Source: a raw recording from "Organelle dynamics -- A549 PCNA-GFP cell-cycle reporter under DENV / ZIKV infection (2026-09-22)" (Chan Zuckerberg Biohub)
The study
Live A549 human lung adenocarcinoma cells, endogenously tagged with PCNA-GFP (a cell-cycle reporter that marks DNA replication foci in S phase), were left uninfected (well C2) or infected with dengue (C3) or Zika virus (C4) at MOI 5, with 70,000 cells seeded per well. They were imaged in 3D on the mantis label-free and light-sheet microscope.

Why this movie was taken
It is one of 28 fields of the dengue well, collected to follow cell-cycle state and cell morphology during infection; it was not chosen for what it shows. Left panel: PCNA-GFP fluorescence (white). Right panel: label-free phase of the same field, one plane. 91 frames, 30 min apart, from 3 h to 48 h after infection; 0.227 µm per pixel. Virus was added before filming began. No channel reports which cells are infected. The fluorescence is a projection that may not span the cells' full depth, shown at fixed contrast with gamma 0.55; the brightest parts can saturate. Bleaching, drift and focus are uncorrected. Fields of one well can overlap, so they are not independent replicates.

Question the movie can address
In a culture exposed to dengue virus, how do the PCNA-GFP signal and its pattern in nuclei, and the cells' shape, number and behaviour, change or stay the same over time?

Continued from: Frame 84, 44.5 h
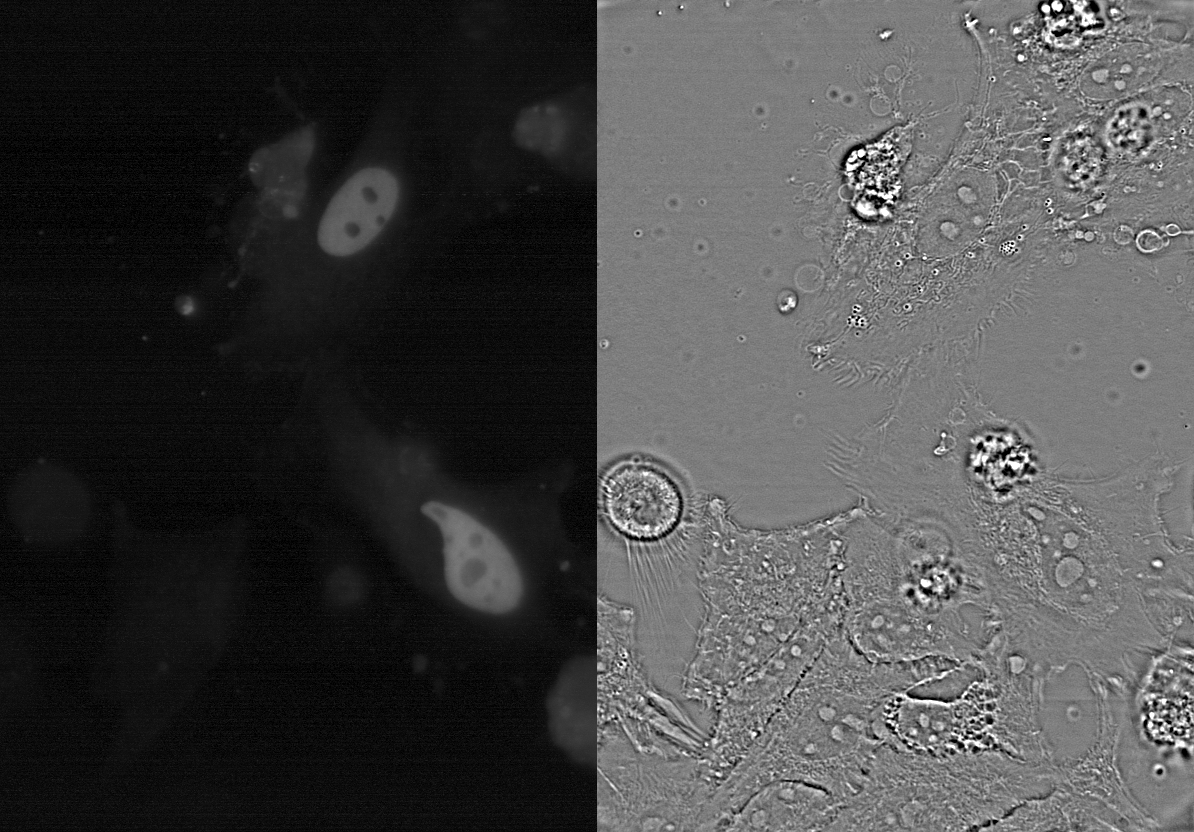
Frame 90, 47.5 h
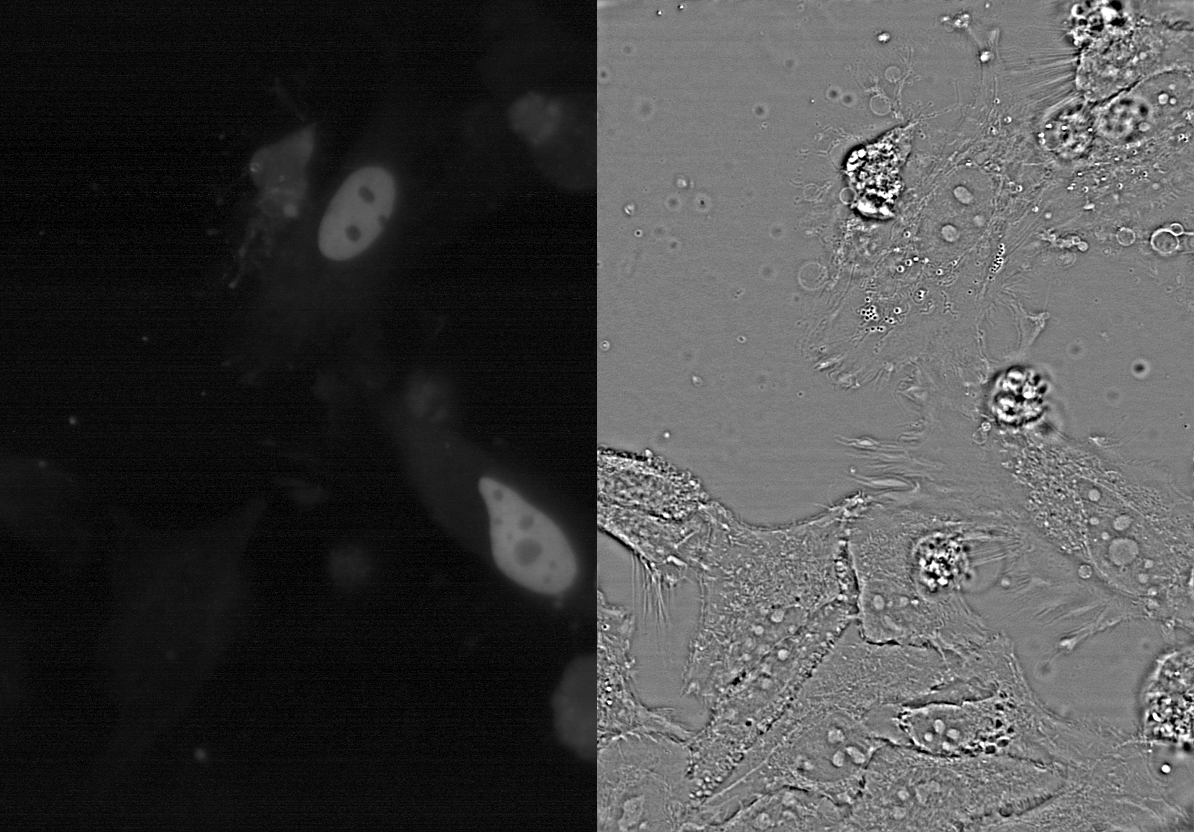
A GFP-dim cell completes mitosis, confirming that the round cell at the field edge was mitotic and that division persists about 45 h into dengue exposure. At 45.0 h it is furrowed across its middle and blebbing at one pole, and by 45.5 h two flattened daughters lie side by side, separated by a clear boundary. Infection status remains unknown.

The younger daughter's nuclear hook relaxes into a blunt taper as the cell shifts away from the older sister, leaving retraction fibres behind. The two smooth nuclei diverge in PCNA level: since 33.5 h the younger daughter's mean nuclear signal has risen by about half, while the older sister's has fallen by about a fifth. Both shared the same light dose, so bleaching alone does not explain the difference. Falling PCNA can mark early cell-cycle exit [PMC5464964], so quiescence is plausible in the older sister, more than 37 h after division. The corpse now sits at the younger daughter's trailing edge, which favours surface carriage over engulfment.

The stressed-looking cell's perinuclear vacuole ring coarsens through 46.5 h and then thins as the gap beside it closes, suggesting partial recovery. Near the corner, a GFP-dim cell has contracted onto taut fibres by 47.5 h; mitotic entry and early death both remain possible.

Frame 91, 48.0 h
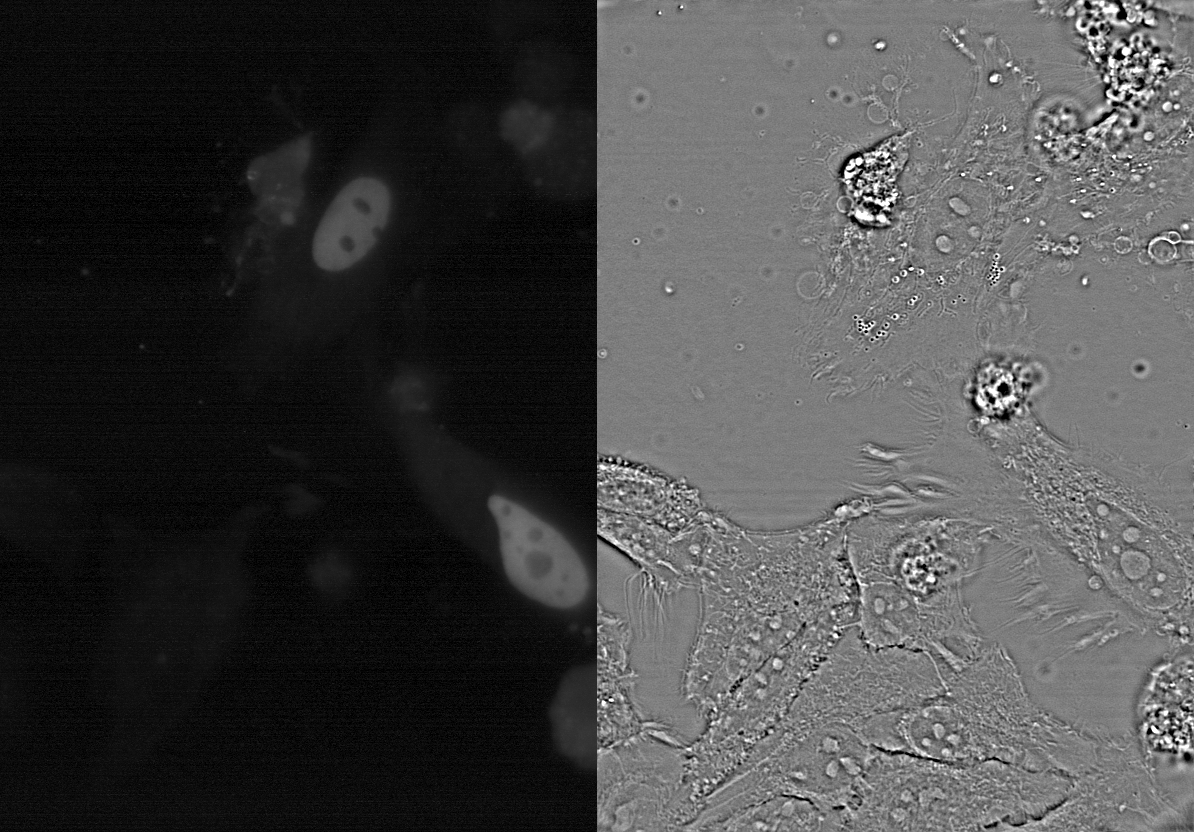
The culture ends with cell death and apparent recovery side by side. Near the corner, the GFP-dim cell that had contracted at 47.5 h has become a bubbly, granular mass in the same place. Its fibres have faded and no metaphase plate or paired daughters appear, so death is now likelier than mitosis, although older dead bodies crowd against it. In contrast, the stressed-looking cell in the cluster loses nearly all of its perinuclear vacuole ring, leaving a clear nucleus with distinct nucleoli. Its stress was therefore largely reversible.

The younger daughter keeps moving away from the older sister, with the corpse still at its trailing tip and retraction fibres left along its former edge. Both nuclei end without replication foci, about 22.5 h and 38 h after division, consistent with long G1 or quiescence. Over 45 h, exposed cells replicated, divided, paused or died. Without an infection marker, dengue's contribution to any one cell's fate cannot be assigned.

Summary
PCNA loads onto DNA during replication and comes off when copying ends, so its foci mark S phase within each nucleus. The isolated cell finished S phase by 6.0 h, reached metaphase at 9.5 h and had divided by 10.0 h; PCNA filled the cell at envelope breakdown and was nuclear again by 10.5 h. The large lobed nucleus replicated from 5.0 h to about 19 h, its fine foci maturing into coarse late-S clusters, and its cell divided by 25.5 h. The older sisters then diverged: the upper switched to foci between 18.5 and 19.0 h and died at 29.5 h, probably by apoptosis followed by secondary necrosis from 33.5 h, while the lower stayed smooth until 48 h, about 38 h after division. Of the younger pair, one probably died and the other remained motile without foci. GFP-dim neighbours divided from 4.5 h to as late as 45.5 h. No death was seen before 22.0 h; afterwards at least six cells probably died, and corpses accumulated.

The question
The movie answers this partly. Early on, PCNA cycled normally between focal, smooth and cell-wide patterns (3.0–26.0 h). After the S-phase death at 29.5 h, no GFP-bright nucleus showed replication foci, and the two followed to the end stayed smooth (37.5 and 48.0 h). Cells mostly spread and migrated, rounding or contracting to divide; dying cells shrank, blebbed and fragmented. Divisions added cells while death and movement across the field edges removed them, so net number is uncertain. In three uninfected fields, some nuclei still showed foci at about 45 h, the cells nearly filled the field and few bodies looked dead; a second dengue field gathered corpses as this one did. A viral effect on survival is therefore plausible. It is not established: this is one well of each kind, the dengue fields were sparser from the start, and no marker shows which cells were infected. Two surviving bright nuclei cannot establish culture-wide arrest.

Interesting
First, the older sisters had opposite fates: one entered S phase, spent about 10 h there without reaching the late pattern, and died; the other stayed out of S phase and lived. The divergence is clear but is one pair. Replication may have made stress lethal, or infection may have differed. Tracking many sister pairs, with viral RNA or NS3 staining, p21 and a live caspase reporter, would test this.

Second, the lobed nucleus took about 14 h to replicate. That timing is solid; the cause is not. It grew from about 330 to 500 µm², so extra DNA is possible, as is replication stress; inherited damage might explain why one daughter probably died and the other did not replicate within 22 h. DNA content, γH2AX and 53BP1 bodies, compared across wells, would help.

Third, the younger daughter's nucleus drew out a knob around a nucleolus by 37.5 h, then relaxed to a taper by 48.0 h while retaining PCNA. Reversible cytoskeletal pulling is likely but unproven; actin and lamin imaging with myosin inhibition would test it.

